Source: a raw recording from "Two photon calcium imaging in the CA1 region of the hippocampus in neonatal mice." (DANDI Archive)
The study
The authors image calcium in hippocampal area CA1 of unanaesthetised, head-fixed mouse pups aged 5 to 12 days, in most sessions recording spontaneous movements at the same time. The collection was made to ask how pyramidal cell and interneuron activity relates to the pup's own movements, and whether this changes with age.

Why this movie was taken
It is one excerpt of spontaneous activity among many, not chosen for its content, so it may be uneventful. GAD-Cre pup 191205_191213, postnatal day 8, CA1 pyramidal cell layer. One grey panel shows two-photon fluorescence of virally expressed GCaMP6s, in both pyramidal cells and interneurons; brightening reports calcium rises. The tdTomato channel marking interneurons is not shown, so cell types cannot be separated by label. No stimulus was given; twitches were recorded at 7.8, 38.2, 43.5, 49.2 and 51.4 s. The clip runs 0 to 59.7 s, 169 frames about 0.36 s apart, each averaging 3 raw frames (about 8.4 Hz). Pixels are nominally 1 µm (374 by 390 µm shown, enlarged 2x). Motion-corrected by the authors, edges trimmed, lightly smoothed, fixed contrast, gamma 0.8; bleaching is uncorrected. Movements can shift the focal plane, and the picture may be rotated or mirrored.

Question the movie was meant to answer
Which cells change in fluorescence, when, and does this bear any relation in time to the recorded twitches?

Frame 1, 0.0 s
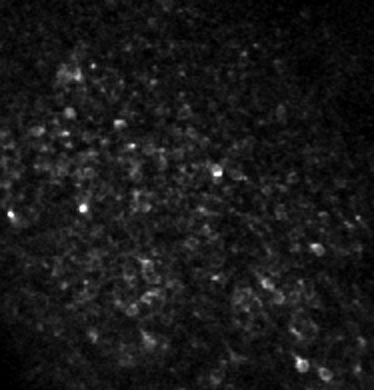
The tissue is the pyramidal cell layer of CA1 in an awake 8-day-old pup, where densely packed glutamatergic pyramidal cells lie among scattered GABAergic interneurons. When a neuron fires, calcium enters through voltage-gated channels and binds GCaMP6s, which brightens quickly and fades over a second or more, so each transient outlasts the spikes behind it. In pups of about this age, other work shows that twitches send sensory feedback through the cortex to the hippocampus, where they can trigger early sharp waves and synchronous firing. That work also places the end of the first postnatal week and the start of the second as the time when perisomatic inhibition strengthens and movement begins to be followed by quiet instead. This pup sits close to that transition, and the recording asks which cells fire around its five twitches.

The first twitch is still 7.8 s away, and the network looks largely quiet: most somata are faint, many of them rings because the sensor is mostly kept out of the nucleus. A few compact cells are much brighter, but one frame cannot tell recent firing from strong expression or high resting calcium. Their shape does not identify them as interneurons, either.

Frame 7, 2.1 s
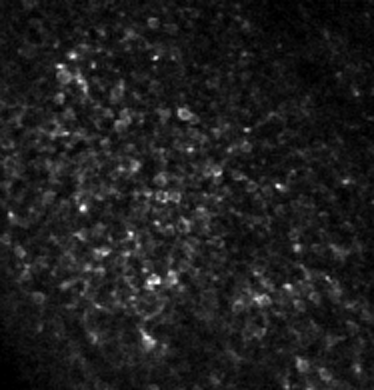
The CA1 network is building up a burst of activity without a recorded twitch, almost six seconds before the first one. A single ring-shaped soma brightens by 0.4 s, peaks near 0.7 s and has lost roughly half of its rise by 2.1 s, as expected for a brief bout of firing reported by GCaMP6s. From about 1.4 s more somata join, and by 1.8 to 2.1 s many scattered cells are bright, including a tight pair and its neighbour deep in the field. The cells light up in turn while persistent cells hold their positions, which favours firing over a focal shift.

The spread over roughly a second, with no obvious wavefront, suggests loose recruitment, probably through shared input or local excitation. An unscored movement cannot be excluded. Several cells that were bright at the start have dimmed, so part of their earlier brightness was probably decaying calcium from firing before the clip.

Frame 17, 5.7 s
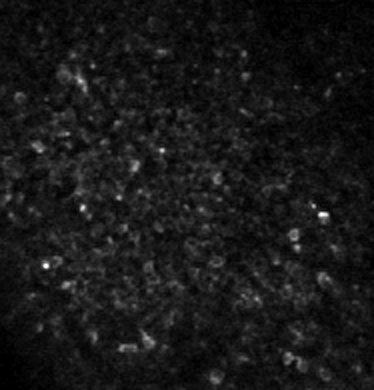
The collective burst subsides in steps rather than all at once, still with no recorded twitch: two smaller groups of CA1 neurons switch on near 3.6 and 4.6 s before firing becomes sparse. The tight pair and its neighbour fade over about two seconds and are hard to pick out by 4.6 s, a decline that fits slow calcium clearance and GCaMP6s unbinding after the spikes have stopped.

As they fade, other somata take their turns. One ring-shaped cell brightens from about 3 s and peaks near 3.9 s, and a cell on the opposite side of the field climbs over the same second and is mostly faded by 5.7 s. A neighbour of the ring cell rises only from 4.6 s and is still bright. Several persistent cells hold their shape and place, so a focal shift is unlikely to explain these staggered onsets.

Grouped onsets about a second apart suggest that shared input or local excitation keeps returning as the burst winds down, while cells that fire alone probably follow their own synaptic drive. Inhibition may help end the burst, but fluorescence alone cannot show it.

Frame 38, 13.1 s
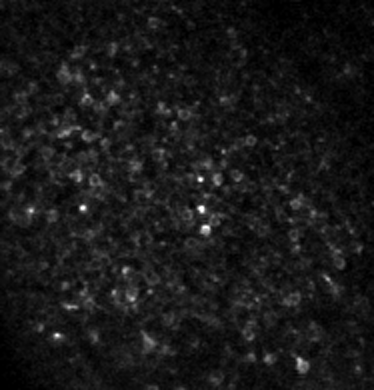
The CA1 network starts a new loose recruitment with the first twitch at 7.8 s, from near quiet. A few somata that fired earlier, including a strong ring-shaped cell in mid-field, are fading at 7.1 to 7.5 s and almost nothing new is switching on. Somata begin to brighten in the frame that contains the twitch, more follow at 8.2 s, and onsets are most frequent near 8.5 s. Two neighbouring elongated profiles join late: one climbs from 8.2 s and the other jumps only at 9.2 s. Both then stay bright and fade smoothly through 13.1 s, which fits calcium left by strong firing.

The start within a few tenths of a second is compatible with sensory feedback from the twitch, but onsets spread over more than a second are not one sharp volley. Recruitments of this size also occur without twitches, so coincidence or continuing movement remains possible. The twitch slightly smears its own frame, too briefly to explain transients lasting seconds.

Activity falls to its lowest near 12 s, apart from a newly bright compact cell. By 13.1 s an adjacent cell and many scattered rings have joined it, a smaller recruitment with no scored twitch. The lull comes four seconds after the twitch, too late to show twitch-driven inhibition by itself.

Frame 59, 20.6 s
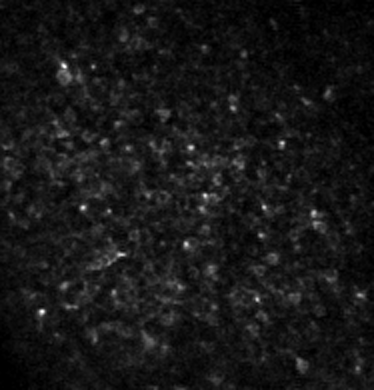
CA1 moves from the loose recruitment at 13 s to a sparser state, then to a second round carried by largely different cells, although no twitch is scored anywhere in this interval. The large compact mid-field cell stays bright at 14.2 s and fades through 17.1 s, a slow tail that fits calcium clearance plus GCaMP6s kinetics. Many rings dim by 15.6 to 17.1 s.

Another compact cell then flares by 18.1 s, remains bright at 19.2 s and is fading at 20.6 s, while scattered others join. A cell near the field's edge dims by 17.1 s and brightens again at 19.2 s, suggesting repeated bouts. Elongated, process-like profiles light up separately at 17.1 and 20.6 s; they could be dendrites of interneurons or pyramidal cells.

One small persistent cell holds its place throughout, arguing against a large focal shift. The turnover probably reflects internally generated or shared synaptic drive, though unscored movement remains possible.

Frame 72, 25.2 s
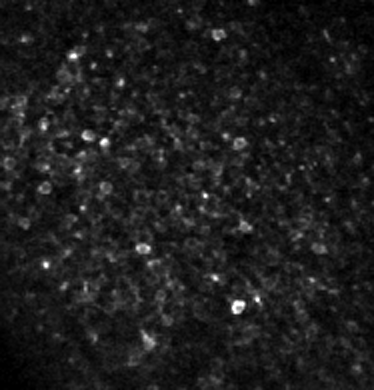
CA1 passes through a lull and then recruits another scattered group of cells, with the next scored twitch still 13 s away. The elongated process-like profile and several compact cells fade together by 22.0 s, as expected once firing stops and calcium is cleared. One compact cell then flares at 22.0 s and stays bright to 25.2 s, well beyond a brief transient, so it probably keeps firing. Its neighbour is bright at 22.7 s and dimming by 23.8 s, so even adjacent cells follow their own time courses.

Recruitment widens at 24.5 to 25.2 s. A mid-field ring-shaped soma and a stronger one deeper in the field, both faint at 24.5 s, are bright 0.7 s later, while small persistent cells stay in place, favouring firing over a focal shift. Like the bursts near 2 and 13 s, this looks internally generated or driven by shared input, though unscored movement remains possible.

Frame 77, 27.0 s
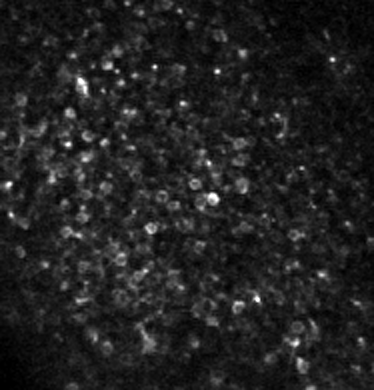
CA1 builds its widest recruitment so far, again with no twitch scored: the last was 19 s ago and the next is 11 s away. It grows out of the rise that began after 22 s, with only a brief pause near 25.6 s. Neurons join in steps. A cluster of three mid-field ring-shaped somata brightens at 25.9 s, a compact cell on the far side flares by 26.3 s, and a soma touching one of the three rises at 26.7 s and is among the brightest by 27.0 s, when many scattered rings are also lit. An elongated profile, perhaps a dendrite or an obliquely cut cell, goes from faint to intense over the same last two frames.

The strong deep cell and another compact cell from 25.2 s fade meanwhile, so this is turnover rather than a uniform gain. Neighbouring persistent somata stay in place, arguing against a large focal shift. Onsets spread over about a second suggest a loosely synchronised population event, probably shared input amplified by local excitation, rather than one sharp volley. An unscored movement remains possible.

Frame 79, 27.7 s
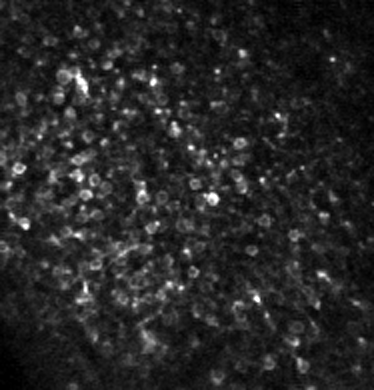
The population event that began near 26 s reaches its fastest growth, as CA1 neurons on one flank join in numbers and others follow across the field while early members start to fade. A soma near that flank's edge jumps by 27.4 s and is still bright at 27.7 s. A ring-shaped neighbour goes from barely visible to faint to intense over the three frames, and several more rings and a tight stacked pair follow by 27.7 s. Two of the three mid-field rings are dimming, while the compact cell touching one of them and the intense elongated profile stay bright, so they may still be firing.

Rises over one or two frames with staggered onsets again fit loose recruitment, probably recurrent or shared excitation arriving while inhibition is too weak or too late to stop it. Thin processes also become clearer, perhaps dendrites carrying calcium. Cells that had fired since 22 s dim in place as their calcium clears, so their decline does not require a focal shift. The last scored twitch is 20 s past.

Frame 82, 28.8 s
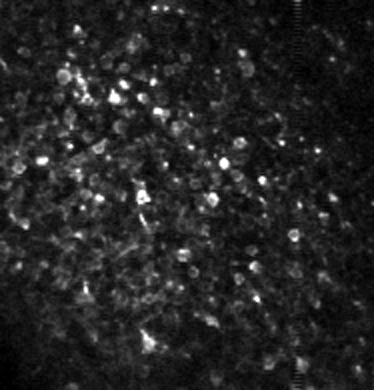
CA1 reaches the peak of this population event near 28.1 s, and the balance then tips from recruitment to decay. New neurons still join at 28.1 and 28.4 s, but far fewer by 28.8 s. Dim rings across mid-field lose about half their signal in a little over a second, no faster than transients decay after other bouts, so calcium clearance is enough to explain their disappearance.

The late joiners rise fast and in place, as firing cells should. A triangular mid-field soma goes from background at 27.4 s to near its maximum by 28.4 s. A thin process below it lights up only from 28.4 s, well after the soma, so it may belong to another neuron. The deep tapering cell almost doubles in brightness by 28.8 s and its outline stands out from the surrounding haze. The intense elongated profile becomes beaded as a ring-shaped soma appears at its lower end, probably through overlapping cells or processes with different time courses.

No jolt marks these frames, which resemble one another closely. A slow creep in depth cannot be excluded, but nothing here requires it. An event this broad with no scored twitch points to internal or shared drive, although smaller unscored movements remain possible.

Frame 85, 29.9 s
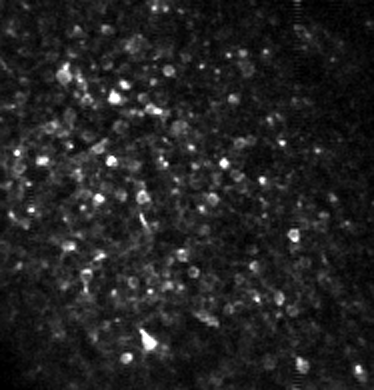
CA1 declines from its peak but recruits a second, smaller group of neurons near 29.5 s, again without a scored twitch. A ring-shaped soma at one end of a short upright process goes from background at 28.8 s to bright by 29.5 s, while the triangular profile at the process's other end, already past its peak, keeps fading. These are probably neighbouring structures with different time courses rather than one cell being redrawn.

Other late joiners behave alike. A compact mid-field cell climbs from a faint spot to intense by 29.5 s, a round soma appears beside the deep tapering cell, and the tapering cell itself brightens steadily to a maximum near 29.9 s. The bright triangular soma in mid-field dims to a ring as its calcium clears, unmasking a nucleus with little sensor, while the process below it fades more slowly.

Successive frames match closely and the older cells keep their places, so turnover among firing neurons explains most of the change, though slight drift in depth cannot be ruled out. Shared or recurrent excitation is probably still reaching cells that missed the first wave. The next scored twitch is still eight seconds away.

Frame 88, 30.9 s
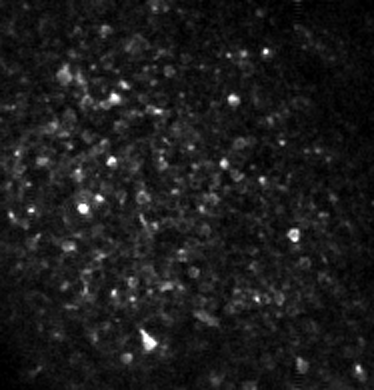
CA1 is coming down from the long recruitment that began near 26 s, and most neurons now dim together while keeping their outlines. A compact blocky soma, the mid-field triangular cell (now a faint ring) and the process below it all fade steadily over the second, and almost no new cells switch on. This fits calcium clearance and GCaMP6s unbinding as firing stops.

A few cells run against the decline. One compact soma, only a small spot at 29.9 s, brightens slightly by 30.6 s and becomes intense by 30.9 s, while its bright neighbour stays in place and dims a little. That is probably a real burst of spikes in one cell. A soma on the opposite flank rises more gradually until about 30.6 s. The deep tapering cell and a strong ring-shaped cell stay bright, the tapering cell already declining slightly, so lingering calcium may be enough to explain them. No twitch is scored here.

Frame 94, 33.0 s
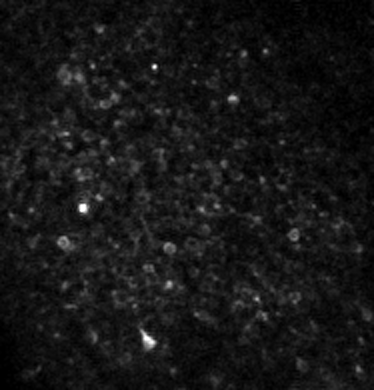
CA1 settles into sparse firing as the calcium left by the long recruitment is cleared. Most somata bright at 30.9 s dim smoothly over the next two seconds while keeping their places, including the neighbour of the intense compact cell. This gradual decline supports a mostly steady plane and slow clearance. The strong ring-shaped cell on the opposite flank also fades, so much of its brightness was probably decaying calcium rather than high baseline. The deep tapering cell declines too, losing about a third of its rise. The intense compact cell also falls, but only slightly and smoothly after its single jump. One strong burst with unusually slow clearance would explain that without continued spiking, though saturation at its centre hides part of the course.

A few neurons join separately: a mid-field soma near 32.0 to 32.3 s, already fading by 33.0 s, then a ring-shaped cell above it that stays bright. At 33.0 s, another ring appears beside the fading blocky soma, and a tiny spot lights up elsewhere. Such isolated onsets suggest individual drive rather than a shared volley. The next scored twitch is five seconds away.

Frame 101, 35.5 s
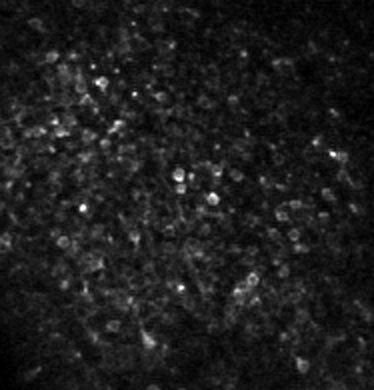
CA1 moves from near quiet into another loose population recruitment, almost three seconds before the next scored twitch at 38.2 s. Until 34.1 s most neurons stay faint and almost no cell switches on. One ring-shaped soma below the intense compact cell brightens by 33.8 s and then fades through 35.5 s, which fits an isolated bout of firing.

From 34.5 to 35.2 s dim rings appear widely as onsets climb, while the deep tapering cell, the intense compact cell and a compact soma on the far flank go on fading from earlier transients at their own slow rates. Recruitment and clearance therefore overlap, and no shift in depth is needed to explain gains beside losses. Outlines hold still while a mid-field ring jumps by 35.2 s, the soma touching it lights up only at 35.5 s, and a nearby ring climbs from faint to intense over the same frames. Scattered cells on both flanks also strengthen.

The staggered onsets again suggest shared input with local excitation. An unscored movement could also contribute.

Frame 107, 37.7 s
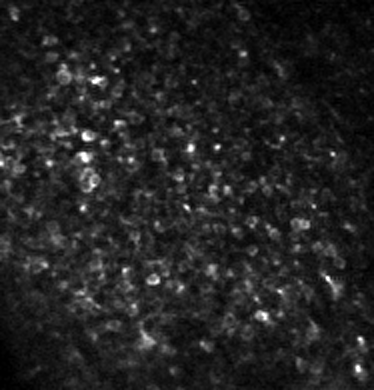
CA1's recruitment passes to new cells and widens in the two seconds before the 38.2 s twitch, so sensory feedback from that twitch cannot be its cause. The mid-field ring and the soma touching it peak by about 35.9 s and then fade in place over more than a second, along with a nearby compact cell, as calcium is cleared and GCaMP6s unbinds.

Other neurons rise in steps. A compact cell appears by 35.9 s, and a ring beside it climbs from 36.2 s to a peak near 37.3 s. On one flank a soma brightens from 36.6 s, a ring near it by 37.0 s and a soma between them by 37.3 s, while two compact mid-field cells become intense only at 37.7 s. Onsets come in two surges, the first near 35 s and the second from 37 s.

This succession probably reflects shared or recurrent excitation, though an unscored movement remains possible. Similar build-ups occurred without twitches, so this one may be coincidental. The deep tapering cell strengthens slightly again, while the small compact cell that flared at 30.9 s goes on dimming as its calcium clears.

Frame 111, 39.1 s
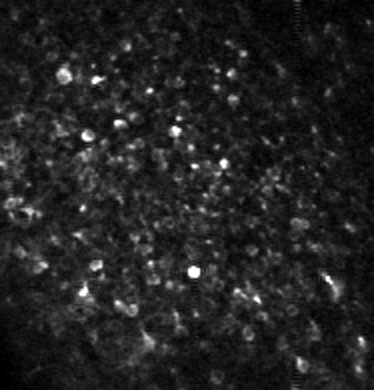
CA1 passes through the 38.2 s twitch without a sharp common volley. Recruitment already under way continues, with new cells switching on at about the same pace for a second after the twitch as for the second before it. One compact mid-field soma is already intense in the 38.0 s frame, and several others are rising with it, but that frame averages over the twitch itself, so their order relative to it is uncertain.

The later onsets are numerous but staggered. A round soma, inconspicuous at 38.4 s, is intense by 38.7 s and brighter still at 39.1 s, while another compact cell flares only at 39.1 s. A large ring-shaped soma on one flank brightens progressively throughout. These delays could fit sensory feedback, but also the succession seen before the twitch.

The clustered rings and a compact cell beside them fade as their calcium clears, so there is turnover rather than network-wide silence. The 38.0 s frame is slightly smeared, as expected if the tissue jolted briefly with the twitch. Cells stay in place afterwards, which favours firing in the strongest risers.

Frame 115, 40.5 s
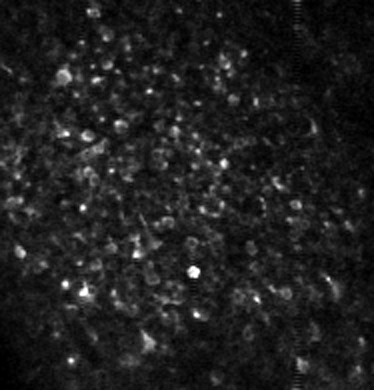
One to two seconds after the twitch, CA1 shows neither a late common volley nor immediate silence: earlier active cells decay while others keep switching on until about 40.2 s, when new onsets drop sharply. The large ring-shaped soma that was brightening until 39.1 s now fades in place, as do a compact mid-field cell and the blocky soma, which fits calcium clearance after firing.

The late risers look like calcium transients, each quick to rise and then fading in place. A thin oblique process brightens at 39.1 to 39.4 s and declines from 39.8 s. It is the one that lit up after 28 s, but the triangular soma above it stays dark this time, so it probably belongs to another neuron. A triangular profile near its base peaks at 40.5 s, and a compact cell beside that climbs from background at 39.8 s to intense by 40.5 s.

Other compact somata appear abruptly at 39.4 and 40.2 s. Their staggered onsets do not suggest a shared, twitch-locked drive. A small drift in depth could add to the redrawing of dim rings, but the course of these transients does not need it.

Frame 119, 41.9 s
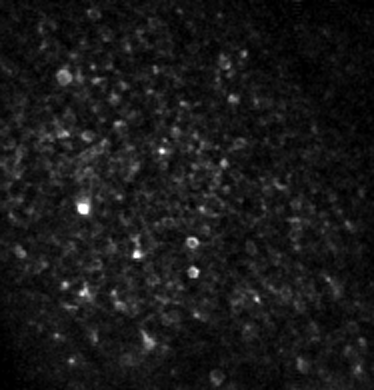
CA1 falls back to sparse firing about three seconds after the twitch, as most neurons dim together and only a few become active. The intense compact soma deep in mid-field fades over the last second and reveals a darker centre. This fits calcium clearance unmasking a nucleus with little sensor, after near-saturated signal had hidden it.

The clearest new firing is in two cells. The ring-shaped soma just above that one was already outlined faintly at 40.5 s, brightens in place by 40.9 s, peaks near 41.2 s and then starts to fade, as expected for a brief bout of spikes. The compact soma that flared at 30.9 s, dim again by 40.5 s, climbs in three frames to intense at 41.6 s, a second burst in the same neuron. A small compact cell further off brightens briefly.

The triangular cell and its process fade too, as their calcium clears. The broad decline comes too late, and GCaMP6s reports it too slowly, to show twitch-driven inhibition.

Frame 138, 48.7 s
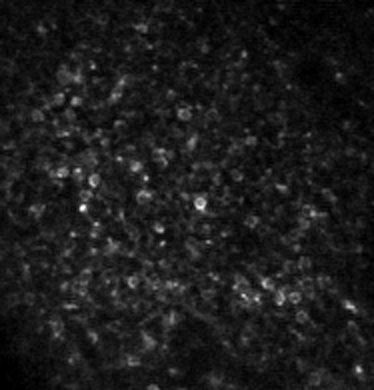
CA1 answers or coincides with the 43.5 s twitch in a small, brief recruitment, then goes quiet near 45 s and builds a broader one before the 49.2 s twitch. From 43.4 to 44.1 s a ring-shaped soma with a compact cell touching it, a ring on the far flank and some two dozen scattered sites brighten, clearly more than in the second before. Mean fluorescence peaks within a few tenths of a second of the twitch. That timing would suit sensory feedback, but the rise is modest and similar ones occur without twitches.

Onsets stop at 44.4 to 44.8 s, and the cells fade in place. New onsets return by 45.1 s and continue through 48.7 s, so any twitch-evoked silence would be short. The compact soma that flared at 41.6 s only declines, slowly and smoothly, as after a single burst.

At 47.6 s the ring above that soma, which had dimmed, is bright again, a second bout in one neuron, and a mid-field ring joins. By 48.7 s a cluster on one flank has lit up, half a second before the twitch. That order favours shared or internal drive, or unscored movement.

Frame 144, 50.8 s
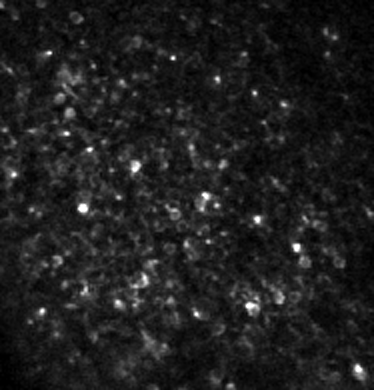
CA1 gives no sharp volley at the 49.2 s twitch. The activity that preceded it dips briefly, then a broader set of neurons switches on about 0.6 to 1.3 s after the twitch. At 49.4 to 49.8 s the frames are slightly smeared, as expected if the tissue moved with the twitch, and many rings are dimmer or softened, so the brief dip cannot be read as inhibition alone. The strong mid-field ring loses its dark nucleus but keeps its place.

Recruitment then comes in steps. A compact cell touching that ring appears at 49.4 s and is intense by 50.1 s, when another flares to its side and the compact soma last active at 41.6 s fires again. A soma in the flank cluster jumps at 50.5 s along with several scattered compact spots, and one more becomes intense at 50.8 s. Such selective jumps, outlasting the smear, favour firing.

The sequel recalls the rise after the 7.8 s twitch, though here it starts a little later and from a busier network. After 38.2 s the pace of recruitment barely changed. A link, through sensory feedback or continuing movement, remains tentative.

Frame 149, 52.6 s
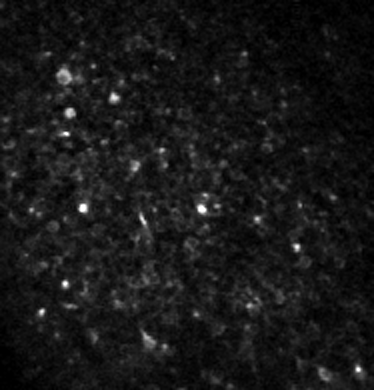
CA1 quiets around the 51.4 s twitch: most neurons recruited over the previous second fade together, and only a few light up. The blocky soma and many rings already dim slightly by 51.2 s and keep fading in place through 52.6 s, and new onsets, already half as frequent from 50.8 s, stop by 52.6 s. This fits calcium clearance after firing that began before the twitch, so the decline alone is not evidence of movement-evoked inhibition, though it does not exclude it.

The new activity is staggered. A compact cell beside the mid-field ring and another on one flank jump in the 51.2 s frame, which averages over the twitch, so their order is uncertain. A round soma above them peaks at 51.5 to 51.9 s and then fades, a neighbour appears at 51.9 s, and a ring nearby strengthens through 52.6 s. These few could carry sensory feedback, but there is no common volley.

The oblique process that lit up after 28 and 39 s brightens again from 51.9 s and is still bright at 52.6 s, a third transient in the same place, and the deep tapering cell rises a little. Slight movement after the twitch may contribute, but calcium in both structures is the simpler reading.

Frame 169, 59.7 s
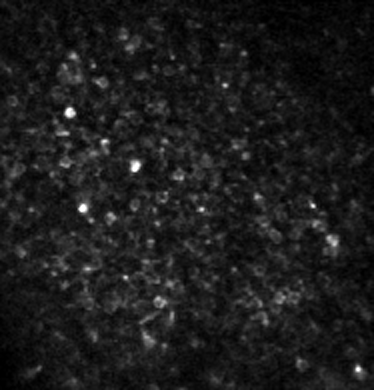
CA1 falls into one of its quietest spells after the 51.4 s twitch, then recruits widely again about seven seconds after it, with no twitch scored. Most cells bright at 52.6 s fade in place by 53.7 to 54.0 s, as calcium clears, and hardly any new cell switches on. A few rings and a compact spot join from 54.4 to 55.1 s, and most are fading by 57.2 s. One persistent compact soma runs against the lull, rising in two steps at 54.4 and 55.8 s, probably from renewed firing; this does not identify it as an interneuron.

By 58.3 to 58.6 s a mid-field soma that had faded flares again and scattered rings join. By 59.0 s another previously active cell reignites, so neurons reuse the same network in separate bouts. A short process beside the deep tapering cell lights up with them, probably carrying calcium too.

Across the clip, broad recruitments occur without scored twitches and none of the five twitches brings a sharp volley. Small, loose recruitments did follow those at 7.8, 43.5 and 49.2 s, so weak coupling to movement is possible. Shared or internal drive probably dominates, and five events cannot settle the role of movement or inhibition.

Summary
In CA1 of this 8-day-old pup, firing opens voltage-gated calcium channels, and GCaMP6s turns the calcium into brightening that outlasts the spikes. The network alternated between sparse firing and loose recruitments, in which scattered neurons lit up one after another over about a second or more. The two largest peaked near 28 s and from 37 to 39 s. Smaller ones peaked near 2.5, 9, 18 to 20, 25, 50.5 and after 58 s, with minor rounds near 13, 44 and 55 s. Cells then faded in place, typically losing half their signal in about 1.4 s, which fits calcium clearance and slow sensor kinetics. Membership turned over from bout to bout, yet most active sites brightened more than once, and most bouts shared about as many sites as chance predicts. No fixed assembly is evident. Shared input and local excitation probably drove this; inhibition may have shaped it but was not visible. Brief tissue jolts slightly smeared the frames near the 7.8, 38.2 and 49.2 s twitches and, weakly, after 51.4 s. No lasting change of plane is evident, and the turnover at 28 to 30 s looks like firing and clearance, though slow drift in depth cannot be excluded.

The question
The movie answers this partly. It shows which cells change: scattered rings and compact somata brighten in staggered order, mostly as individuals. No sharp common volley followed any of the five twitches, but the timing is not clearly independent of them. Loose recruitment began with the 7.8 s twitch from near quiet, a small one accompanied the 43.5 s twitch, and one followed the 49.2 s twitch by 0.6 to 1.3 s (50.1 to 50.8 s frames). At 38.2 s recruitment was already under way and continued at about the same pace. Quieting around 51.4 s had begun by 50.8 s. In the first second around and after the twitches, onsets were about 1.5 times what shifted twitch times give, an excess that weakens when only strong events are counted. The largest recruitment, near 28 s, and those near 2.5, 19, 25 and 58 s had no scored twitch. Weak coupling therefore remains possible, given five twitches, slow GCaMP6s and unlabelled interneurons. In another clip of the same pup, onsets roughly doubled around and just after its movements.

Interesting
1. The two largest recruitments are about 10.6 s apart, but the smaller ones fall at irregular spacings of roughly 3 to 9 s. A slow rhythm of network recovery or brain state is possible. Confidence is low, because one minute holds few cycles. Autocorrelation over longer recordings, with hippocampal electrodes and sleep-wake scoring, would test it.

2. One compact soma fires in separate bursts, near 8.5, 30.9, 41.6, 50.1, 54.4 and 55.8 s, and takes about 3 to 5 s to lose half its rise, much longer than most cells. Two of these bursts begin within a second of a twitch. It could be unusually excitable, carry more sensor or be an interneuron; interneurons and pyramidal cells are reported to differ in calcium dynamics at this age (PMC7438055). Confidence is high for the recurrence and low for the cause, and saturation exaggerates its slow decay. Comparison with tdTomato and targeted stimulation would help.

3. The build-ups before 38.2 and 49.2 s may share a drive with the coming movement, such as an arousal change or an unscored smaller movement. Confidence is low, since similar build-ups lacked twitches. Twitch-triggered averages against shuffled times over the whole session, with muscle recording and volumetric imaging to track depth, would test it.

